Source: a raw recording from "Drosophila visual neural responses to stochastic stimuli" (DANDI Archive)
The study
The authors imaged motion-detection neurons in the optic lobe of living fruit flies viewing visual stimuli, and manipulated single cell types to ask how input timing sets the speed tuning of direction-selective T4 (light edges) and T5 (dark edges) cells. T4 receives excitation from Mi1 and Tm3 and inhibition from Mi4 and the amacrine cell CT1.

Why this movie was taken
It is one of many recordings across genotypes, not chosen for what it shows, so it may be uneventful. This female fly has CT1 synapses blocked by tetanus toxin; T4 and T5 express GCaMP6f, which brightens as calcium rises. Two-photon imaging, 930 nm. Left: fluorescence at fixed contrast. Right: change from each pixel's 25th percentile in this clip (dF/F, black -64.7%, white +531.0%, dim pixels damped). The clip covers 0 to 59.69 s in 195 frames, each averaging 4 raw frames (assumed 13 Hz; the series header says 3 Hz), out of 12762 raw frames. Smoothed by 1 px, enlarged 2x. Stored frames appear already motion-corrected, so black margins and jumps can occur; two strongly shifted raw frames were moved back. Stripes or uniform flicker are probably stray stimulus light. The stimulus during the clip, the scale and the orientation are not recorded.

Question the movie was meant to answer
With CT1 output blocked, when and where does calcium in T4 and T5 change during the session, if at all?

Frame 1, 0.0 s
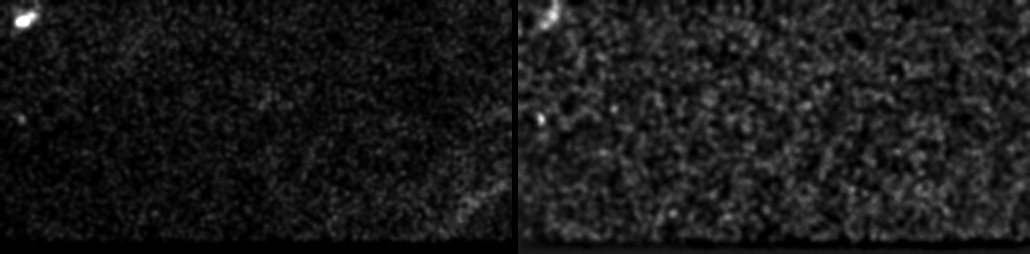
T4 and T5 neurons compute local motion: T4 dendrites in the proximal medulla detect moving light edges, T5 dendrites in the lobula detect moving dark edges, and both send axons to four direction-specific layers of the lobula plate. In T4, fast excitation from Mi1 and Tm3 is combined with inhibition from Mi4 and CT1, and the relative timing of these inputs helps set which speeds the cell prefers. CT1 is a wide-field amacrine cell that, from other work, releases GABA onto both T4 and T5 through terminals that act almost independently in each column. Here tetanus toxin, which cleaves the synaptobrevin needed for vesicle fusion, should silence that output while the other inputs remain, so the experiment asks how calcium behaves without it.

At the start, most of the imaged neuropil is near resting calcium: GCaMP6f is so dim that photon noise dominates the dF/F. One compact structure at a corner is bright and above its own baseline, with a smaller one nearby, so these may be neurites or terminals already active. A faint oblique band in the opposite corner, probably labelled neurites, shows no clear rise. One frame cannot separate activity from slight tissue movement, or tell T4 from T5.

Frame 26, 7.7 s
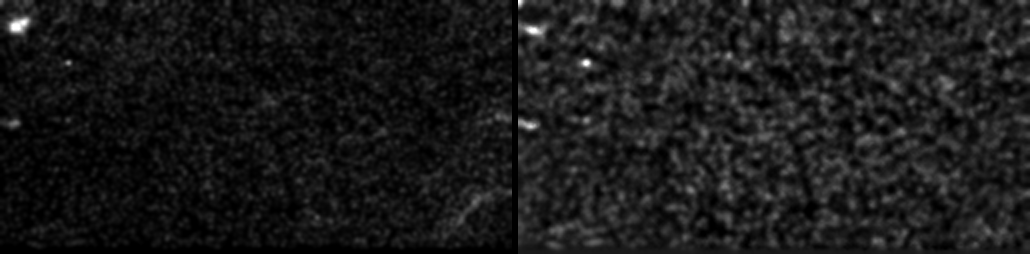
T4 and T5 show no convincing calcium response over these eight seconds; the labelled neuropil stays close to its resting level, with no wave or layer-wide rise. The uniform stray light over the field also holds nearly steady, so the display was probably unchanging and gave these motion detectors little to report. The compact bright structure stays bright but drifts by about half its own width, mostly around 4 to 5.5 s, and dims by roughly a quarter, while its dF/F highlights and those of its smaller neighbour flare and fade as they move onto previously dim tissue. That favours brain movement over the activity I suggested earlier, though a small calcium change could be hidden beneath it. The oblique band of probable neurites also persists without a clear rise.

Tiny puncta flash for one frame each at scattered places, including two at 6.8 s and one near the bright structure at 7.7 s. None recurs, so they are probably noise, although a brief event in a single terminal cannot be excluded.

No ongoing bursts appear here despite the CT1 block. Silence is plausible if T4 and T5 still need coordinated excitation from their other inputs, but without a control the effect of the block cannot be judged.

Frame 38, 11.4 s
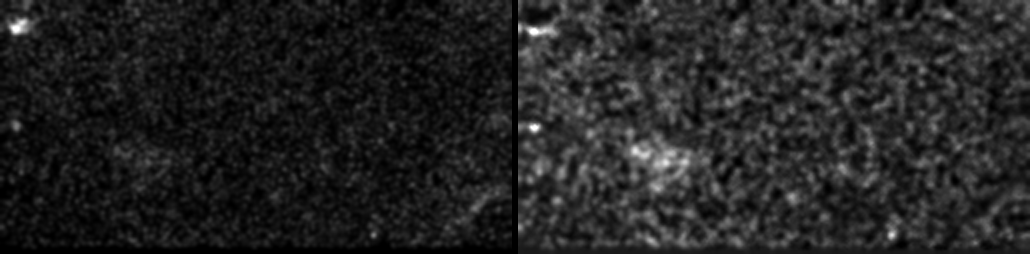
A local group of T4 or T5 processes has probably just raised its calcium, the first candidate response in this clip. A patch of previously dim neuropil brightens between 10.8 and 11.4 s, with several bright spots in a diffuse glow rather than one punctum. The compact bright structure barely moves over that step, so sideways brain motion explains this poorly. A shift in depth remains possible, and the patch must persist or recur.

The whole field has also been brightening since about 8.5 s, by a similar amount in bright and dim tissue. That uniform rise is probably stray light from the display and not calcium, but it suggests that the fly's view is getting brighter, and the patch rises well above it. A visual drive is therefore likely, perhaps a bright edge, which would favour T4, the cells that respond to moving brightness increments (PMC5582866). A rise within about 0.6 s fits calcium entering through voltage-gated channels after excitatory input. Because the optic lobe is retinotopic, neighbouring columns may have been driven together, and excitation would then survive the CT1 block.

The earlier punctum vanished by 8.3 s without recurring, so it remains unsupported. The oblique band shows no sustained rise.

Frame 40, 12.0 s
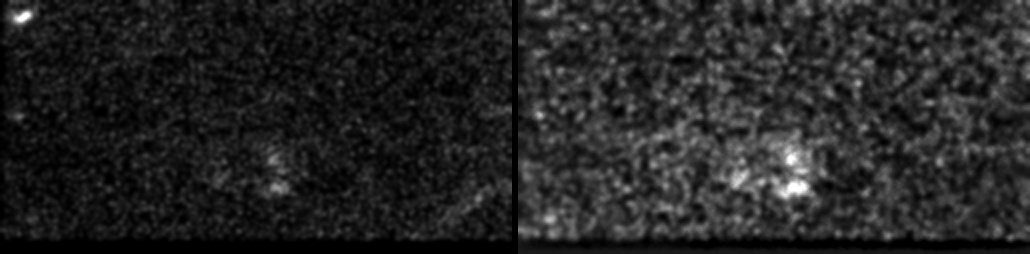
Neighbouring groups of T4 or T5 processes now appear to raise their calcium in turn, so activity travels through the neuropil. The patch seen at 11.4 s is joined at 11.7 s by a second on the side toward the oblique band. By 12.0 s two stronger foci have lit farther along, while the second patch has weakened and the first has largely faded. This strengthens the case for a real response: the compact structure shifts only slightly, far less than the activity advances, though a small depth change could still affect brightness.

Because neighbouring columns view neighbouring points in space, a moving edge or bar probably excited them in order, with each calcium rise decaying behind it. Spontaneous spread is less likely but not excluded without the stimulus record. If visual, the sequence shows that excitation still drives brief, local responses with CT1 blocked. It cannot show whether speed tuning or direction selectivity is normal.

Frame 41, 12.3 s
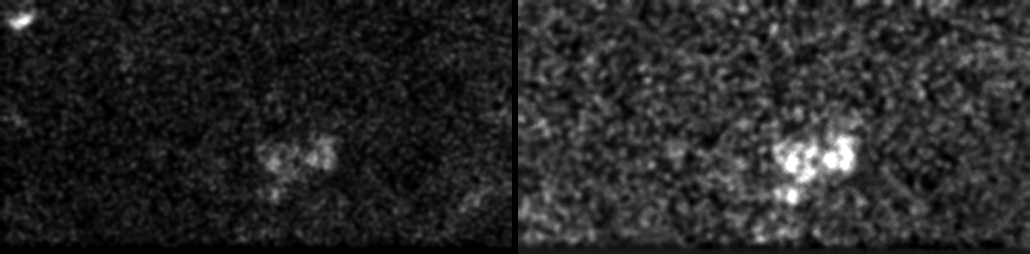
The activity keeps advancing: a further group of T4 or T5 processes raises its calcium on the side toward the oblique band, while groups behind it recover. This new group, at resting brightness at 12.0 s, is now among the strongest. The group behind it stays active and has broadened into several bright spots, whereas its lower focus has shrunk and the patch farther back has faded to background. The compact structure moves only a few pixels, so sideways motion cannot explain the advance.

The step is similar in size to the previous one, which suggests steady travel and strengthens the moving-edge or bar interpretation over irregular spontaneous firing. The separate spots are probably dendrites or terminals of several neurons. Neighbouring groups overlap in time partly because GCaMP6f decays more slowly than it rises and each frame spans about 0.3 s, so the overlap is not evidence that losing CT1 inhibition prolongs responses.

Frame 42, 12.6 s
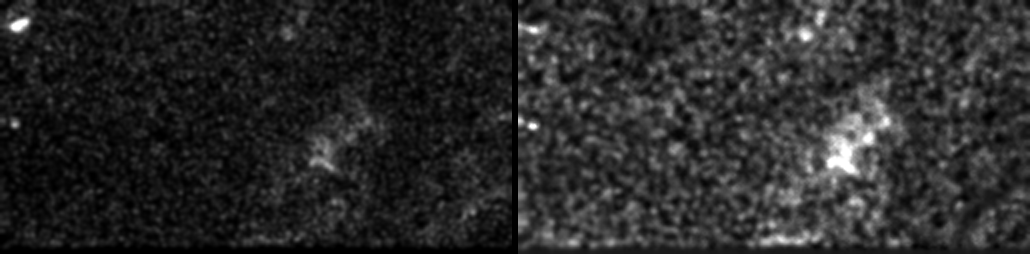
The response still advances among T4 or T5 processes, and it now spans more of the neuropil: calcium rises in a chain of small spots running obliquely ahead of the leading group, passing to one side of the oblique band. The leading group stays active, though its separate spots have merged into a branched shape, while the group behind falls to near background within one 0.3 s step.

Small groups also light on either side of the main path, toward both margins of the field, at about the same distance along the direction of travel as the leading group. They fit the flanks of one broad front, as an edge crossing many retinotopic columns at once would produce. The alternative is a change in depth, because the compact structure brightens in the same frame and other processes may have come into focus; some of the abrupt fading behind the front could then be lost focus rather than calcium clearance. The compact structure moves about five pixels, too little to account for the new chain. Progressive excitation along a front is the better reading, with no sign that activity lingers without CT1 output, though a control is needed to compare response duration.

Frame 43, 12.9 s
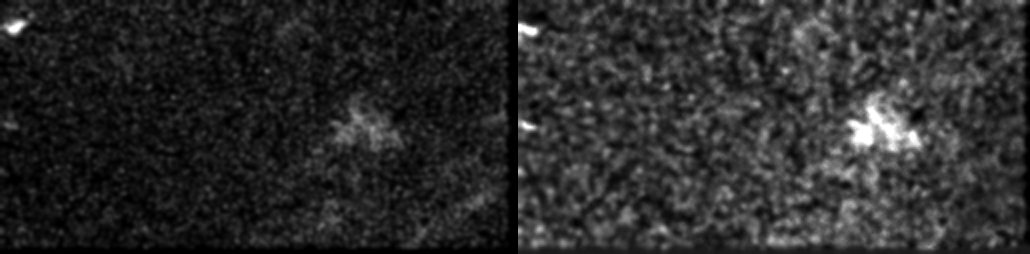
The wave of activity has moved into the next T4 or T5 processes: the chain that was beginning to respond at 12.6 s now carries the strongest calcium, having grown from small spots into a broad cluster of thick, branching patches. A further focus has lit beyond it, back on the side toward the oblique band, where the neuropil was near rest one frame earlier. Meanwhile the branched group that led the response has dropped sharply. The compact structure moves only about four pixels, far less than this handover.

The flanks of the front behave differently from each other. The group at the margin on the side away from the oblique band weakens, while thin processes on the opposite margin stay raised and spread toward the band. This supports one broad front crossing several columns at once, as a long edge in the visual field could produce, and makes a momentary change in focus less likely because both the chain and one flank persist or grow as the front passes. Excitation still appears brief in each place with CT1 blocked.

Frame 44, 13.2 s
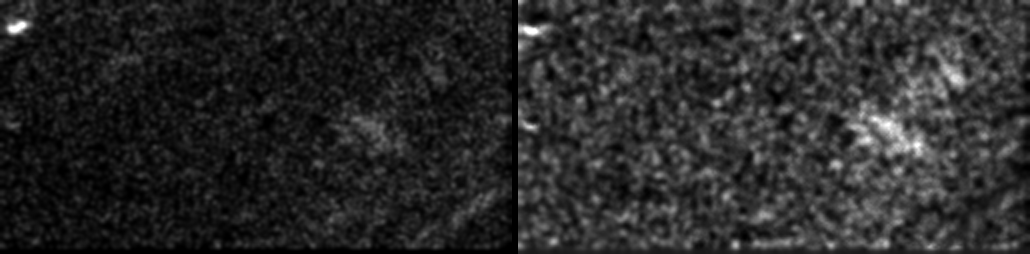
The leading T4 or T5 group is already losing calcium, while a second, weaker group begins to respond farther along. The broad cluster that peaked at 12.9 s dims throughout but stays in place. Its trailing patch falls most, leaving an oblique strip and the focus nearest the oblique band still above rest. This back-to-front recovery fits excitation that has passed the trailing processes first, with GCaMP6f decay prolonging the tail.

The new elongated group lies beyond a gap of only faintly raised tissue, on the side away from the oblique band, while thin processes on the opposite flank stay raised. Both lie at or behind the leading edge of a broad front, so the wave is probably reaching different columns, or processes in different layers, at slightly different times. The compact structure moves only a few pixels, so sideways motion does not explain this, but one frame cannot exclude a depth change. With CT1 blocked, the strongest response still starts to fall within about 0.3 s, though other inhibition or the stimulus leaving could end it.

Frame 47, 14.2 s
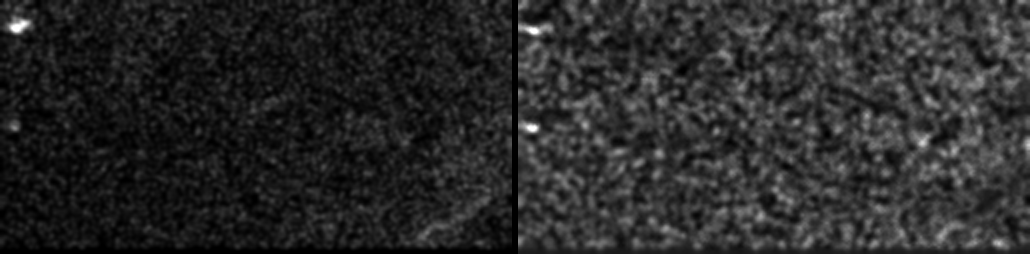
The T4 or T5 front reaches the tissue beside the oblique band and then the response ends. The broad cluster shrinks to small foci by 13.5 s and is close to background by 13.8 s. As it fades, another group rises right beside the band, peaking at 13.5 s and lingering faintly to 14.2 s, so the wave crossed the imaged neuropil in a little over two seconds. The elongated group on the far flank is also raised at 13.5 s, weakens at 13.8 s and vanishes by 14.2 s. Survival over two or more frames at several sites makes a momentary focus change less likely.

Recovery within about 0.6 s fits calcium extrusion plus GCaMP6f decay once drive stops, probably because the edge left these cells' receptive fields. The uniform stray light stops climbing as the wave ends and stays high, so the display probably finished brightening at about the same time; steady brightness then drives no further response. The episode lasted under three seconds with no runaway activity despite the CT1 block. Mi4 still inhibits T4, but T5 has no Mi4 input and CT1 is its only inhibitory columnar input (PMC6338461), so brief responses in T5 would need another explanation.

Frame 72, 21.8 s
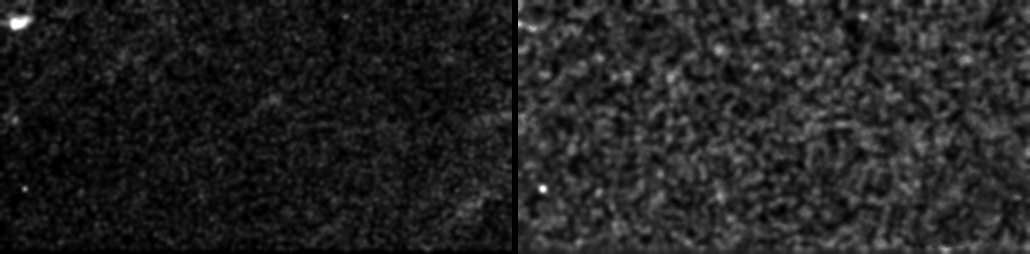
T4 and T5 return to quiet and stay near resting calcium for the next seven seconds, with no second travelling response. The focus that lingered at 14.2 s sinks into noise, and the neuropil that responded shows no rebound. The uniform stray light stays high and nearly steady until about 20.5 s, then starts to fall. A bright but unchanging view would give motion detectors nothing to report, which fits this silence; the first dimming has not yet reached these cells with a visible response.

The isolated puncta at 15.4 and 21.8 s each last a single frame at different places, so they are probably noise rather than calcium events in single terminals. The compact structure blurs at 15.4 s and sharpens again, which points to movement or a focus shift, so its flickering dF/F is not evidence of activity.

This quiet suggests that blocking CT1 output does not by itself make these cells fire continuously, even in steady light. The earlier response was therefore probably triggered by the change in the stimulus, although rare spontaneous activity remains possible.

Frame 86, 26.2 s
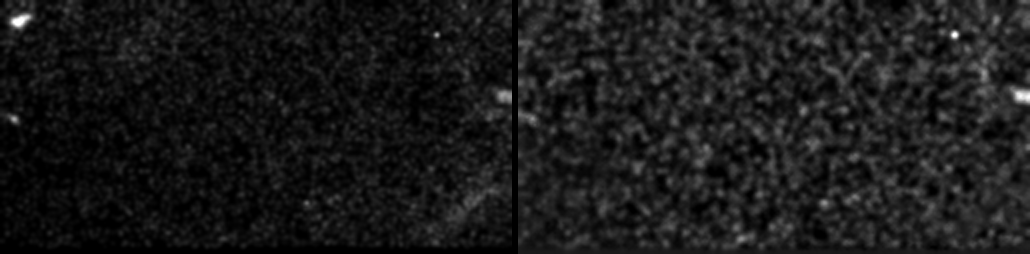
T4 or T5 processes respond a second time, again in sequence and again toward the oblique band, though more weakly than before. A faint streak at 23.1 s and a diffuse rise at 23.4 to 23.7 s are followed at 24.0 s by a broader patch farther along. By 24.6 s the strongest calcium lies farther still, in a cluster with a branch running obliquely ahead, at places that also responded in the first episode and in the same order. All of it is near rest by 25.5 s. The compact structure moves far less than this advance, so sideways motion is a poor explanation.

This time the uniform stray light is falling, from about 20.5 s and fastest as the wave passes, whereas it rose during the first response. The display was therefore probably darkening, perhaps as a dark edge crossed in the same direction. T5 responds to brightness decrements and T4 to increments (PMC5582866), so T5 is the likelier source now and T4 the likelier source before. The smaller amplitude could reflect that change of cell type, adaptation or a different focal depth. Recovery is again brief despite the CT1 block.

The bright spot newly present at the edge at 26.2 s may be a neurite shifted into view, and the isolated puncta at 24.0 and 26.2 s remain unsupported.

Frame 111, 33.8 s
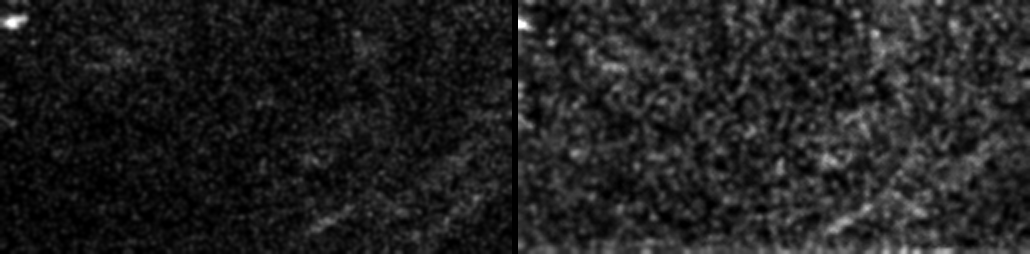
T4 and T5 stay near resting calcium for about six and a half seconds after the second response, then a third begins beside the oblique band. From 26.5 to 32.6 s no focus travels, although a small patch nearer the compact corner structure is weakly and steadily raised from about 32 s. The uniform stray light has settled at its lowest level, so the view was probably dark and unchanging. At 33.2 s an oblique process running alongside the band brightens and stays raised at 33.5 s. By 33.8 s it dims while a thin, roughly parallel process on its inner side brightens, together with weaker patches farther from the band.

The compact structure holds fairly steady at 33.2 and 33.5 s, so sideways motion explains this onset poorly; it shifts toward the corner only at 33.8 s, when new focus could add to the pattern. The stray light also begins a steep rise at about 33.5 s. Part of the diffuse brightening at 33.8 s is therefore display light, but it suggests that a brighter view is arriving and is driving these cells, probably T4.

The preceding quiet again argues against continuous firing when CT1 output is blocked.

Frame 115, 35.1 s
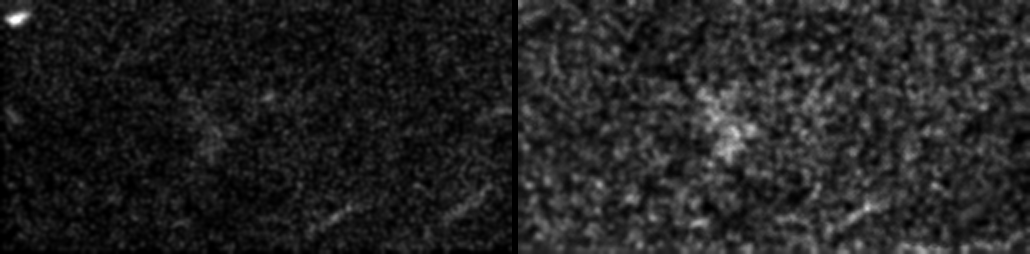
The third response travels through T4 or T5 processes away from the oblique band, opposite to the first two. After the processes beside the band, calcium rises at 34.2 s in two foci farther in, then at 34.5 s in a curved process farther away while the earlier foci weaken. A neighbouring cluster remains bright at 34.8 s, and by 35.1 s it has faded as a more distant, diffuse patch takes over. The compact structure moves far less than this, although its changing shape before 34.8 s means focus may affect brightness.

The stray light climbs steeply over the same second, so this is again a brightening view. An edge moving the other way would excite the retinotopic columns in reverse order, probably driving a T4 subtype with the opposite preference to the one active in the first episode. These frames cannot identify subtypes or test selectivity without CT1 output.

The thin oblique process stays raised through 35.1 s as activity moves away. The same processes also rose as the first response passed, so calcium is plausible, with slower clearance or a focus shift explaining why it lasts longer than the other sites.

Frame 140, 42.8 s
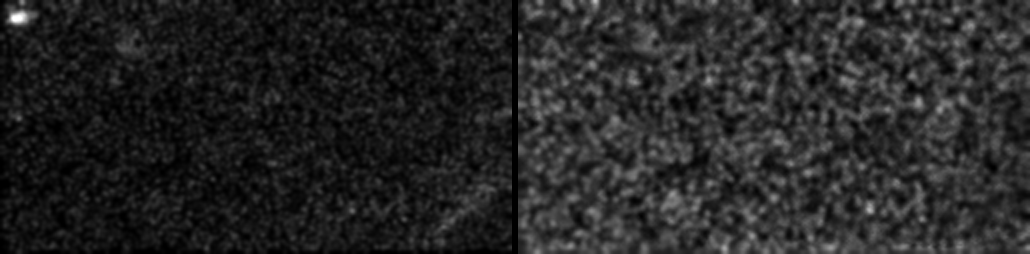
The third response runs on to the far side of the T4 and T5 neuropil, then these cells return to rest. By 35.4 s activity has moved to a patch beyond the one seen at 35.1 s, and at 36.0 s a faint group rises close to the compact corner structure, so the wave crossed the field in under three seconds. By 36.3 s it is gone. This fits excitation leaving and calcium being cleared, with no prolonged firing despite the CT1 block. The thin oblique process fades gradually over the same second, consistent with falling calcium, though a focus change could contribute.

A weak, diffuse rise then appears near the oblique band at 37.5 to 38.2 s, at a site that responded in the earlier waves. It accompanies a second, smaller climb in the stray light, so it may be a faint response to further brightening, but it does not travel. From then on the light is high and steady and no focus grows or travels, much as after the first response. A faint rounded structure near the compact one at 42.8 s shows little dF/F, so it may be resting tissue entering focus.

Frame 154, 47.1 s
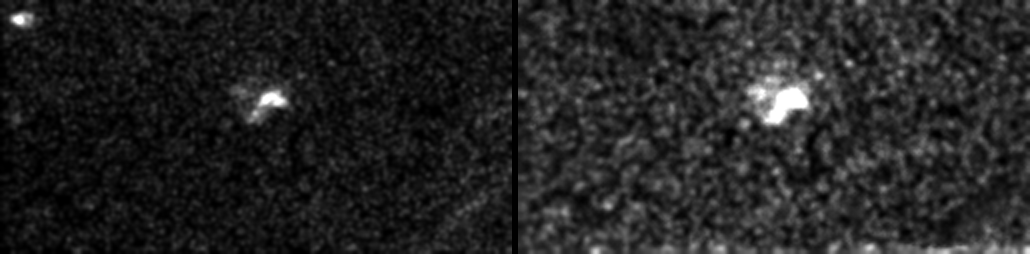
T4 or T5 processes begin a fourth response at 46.2 s, after about three quiet seconds. A ring-shaped group on the side of the field toward the oblique band rises at 46.2 s, peaks at 46.5 s and fades by 46.8 s. At 47.1 s a compact, branched cluster farther from the band jumps from noise to the strongest calcium in the clip so far, with a weaker glow on its side toward the compact corner structure. That structure moves only slightly, so sideways motion cannot explain the sequence. A change in focus, suggested by the blurred oblique band at 46.5 s, could add to the ring, but the same place lit early in the third response, which favours calcium over an unrelated cell body.

The activity thus seems to move away from the band, as in the third response. The stray light has been falling since about 44 s, so the display was probably darkening and T5 is the likelier source. Strong local excitation evidently remains possible with CT1 blocked.

Earlier, from 42.8 to 43.7 s, the faint rounded structure near the compact one brightens and then fades in place by about 44.3 s. The tissue shifts over the same second, so this may be focus rather than activity.

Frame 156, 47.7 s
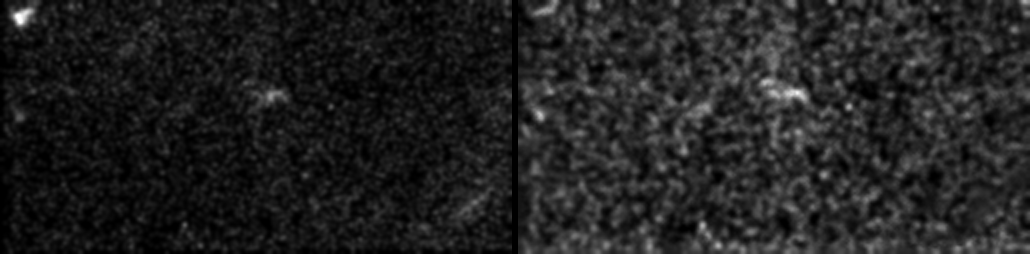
The fourth T4 or T5 response is already fading at its strongest site, with calcium falling mainly where it rose. The branched cluster dims only slightly by 47.4 s, keeping its shape and a diffuse glow on the side away from the oblique band. It then drops sharply by 47.7 s: the lower branch is lost and a weak arch remains. A response held for about two frames before decaying in place supports a real calcium transient over a momentary focus change. However, the compact structure shifts and changes shape during the steep drop, so lost focus may exaggerate it.

Probably the edge has passed and calcium is being cleared, with GCaMP6f decay leaving the arch. The quick recovery again gives no sign of prolonged firing without CT1 output. A faint patch farther from the oblique band at 47.7 s continues the outward order set by the ring-shaped group and this cluster, but it is close to noise, so the handover still needs a stronger group beyond it. The isolated punctum at 47.4 s lasts one frame and is unsupported.

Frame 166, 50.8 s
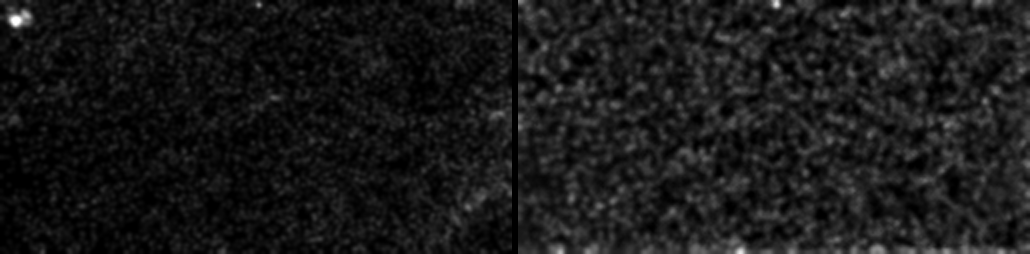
The fourth response travels on: T4 or T5 processes much nearer the compact corner structure raise their calcium at 48.0 s and peak at 48.3 s, as the earlier cluster falls to noise. At 48.0 s a weaker group also shows between the two sites. The activity has therefore run away from the oblique band in several steps since the ring-shaped group of 46.5 s, in the same direction as the third response. The compact structure barely moves between 48.0 and 48.3 s, so sideways motion is a poor explanation, though a depth change could alter which branches show.

The new group has a broad patch with a separate oblique process beside it. By 48.6 s only a diffuse glow remains, and by 49.2 s almost nothing, so calcium again clears within about a second, without prolonged firing despite the CT1 block. The stray light falls fastest around this time and levels off by about 50.5 s, as expected if a dark edge was finishing its sweep.

The neuropil then stays near rest to 50.8 s. A rounded spot at 49.2 s lies where the strong cluster had been and coincides with a tissue shift, so it is probably a resting process in focus rather than new activity.

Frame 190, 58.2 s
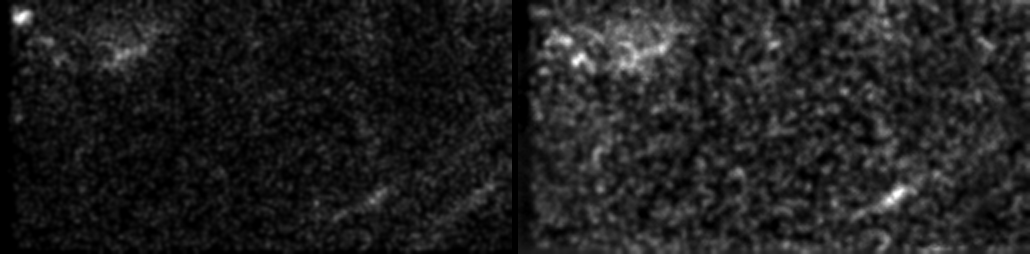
T4 or T5 processes begin a fifth response after about five quiet seconds, starting near the compact corner structure. A faint streak at 55.7 s grows through 56.0 s into a diffuse patch that stays raised in every frame from then on. The patch is strongest at about 57.5 s, and by 58.2 s it shows branched processes within a glow, with new bright spots nearer the compact structure. The brain shifted at about 56 s, but the patch kept growing after the tissue came back, so sideways motion explains it poorly; a depth change could add to it.

A thin oblique process beside the oblique band also brightens from 57.5 s, far from this patch, much as such processes did at 33.2 to 35 s. Two distant sites active together do not fit one narrow front crossing the field; they could belong to different layers or subtypes, or to an edge moving along another axis.

The stray light, low since about 50.5 s, begins to climb at about 56 s, so the display is probably brightening again and T4 is the likelier source. Calcium has now stayed raised in one place for over two seconds, longer than in earlier episodes. A slower or differently directed edge would do this, so it is not yet evidence for an effect of the CT1 block.

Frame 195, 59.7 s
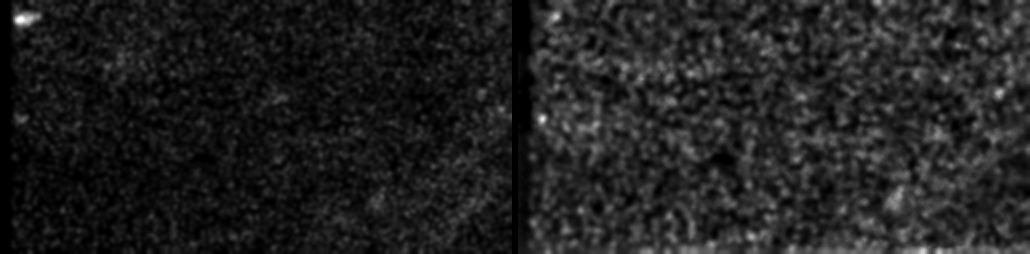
The fifth T4 or T5 response fades: processes near the compact corner structure lose calcium largely in place, with no clear handover to a neighbouring group. They stay active at 58.5 s, shrink to one focus within a weak glow by 58.8 s, and are weak by 59.4 s. This site was raised for about three seconds, longer than any single site in the earlier waves, but its decay over about a second still fits excitation ending and calcium being cleared, with no runaway firing despite the CT1 block.

The thin process beside the oblique band outlasts them, staying bright until 59.4 s and fainter at 59.7 s. It could be a separately driven neurite, but it alternates between short and long shapes while the compact structure also changes shape, so focus probably contributes. The stray light is still high at the end, so the stimulus may not be over and the clip may cut this response short.

Across the minute, T4 and T5 gave local responses separated by quiet, four of them travelling, and each came while the display light was rising or falling. Excitation driven by vision therefore probably survives without CT1 output, but any change in speed tuning cannot be judged without the stimulus itself and a matched control.

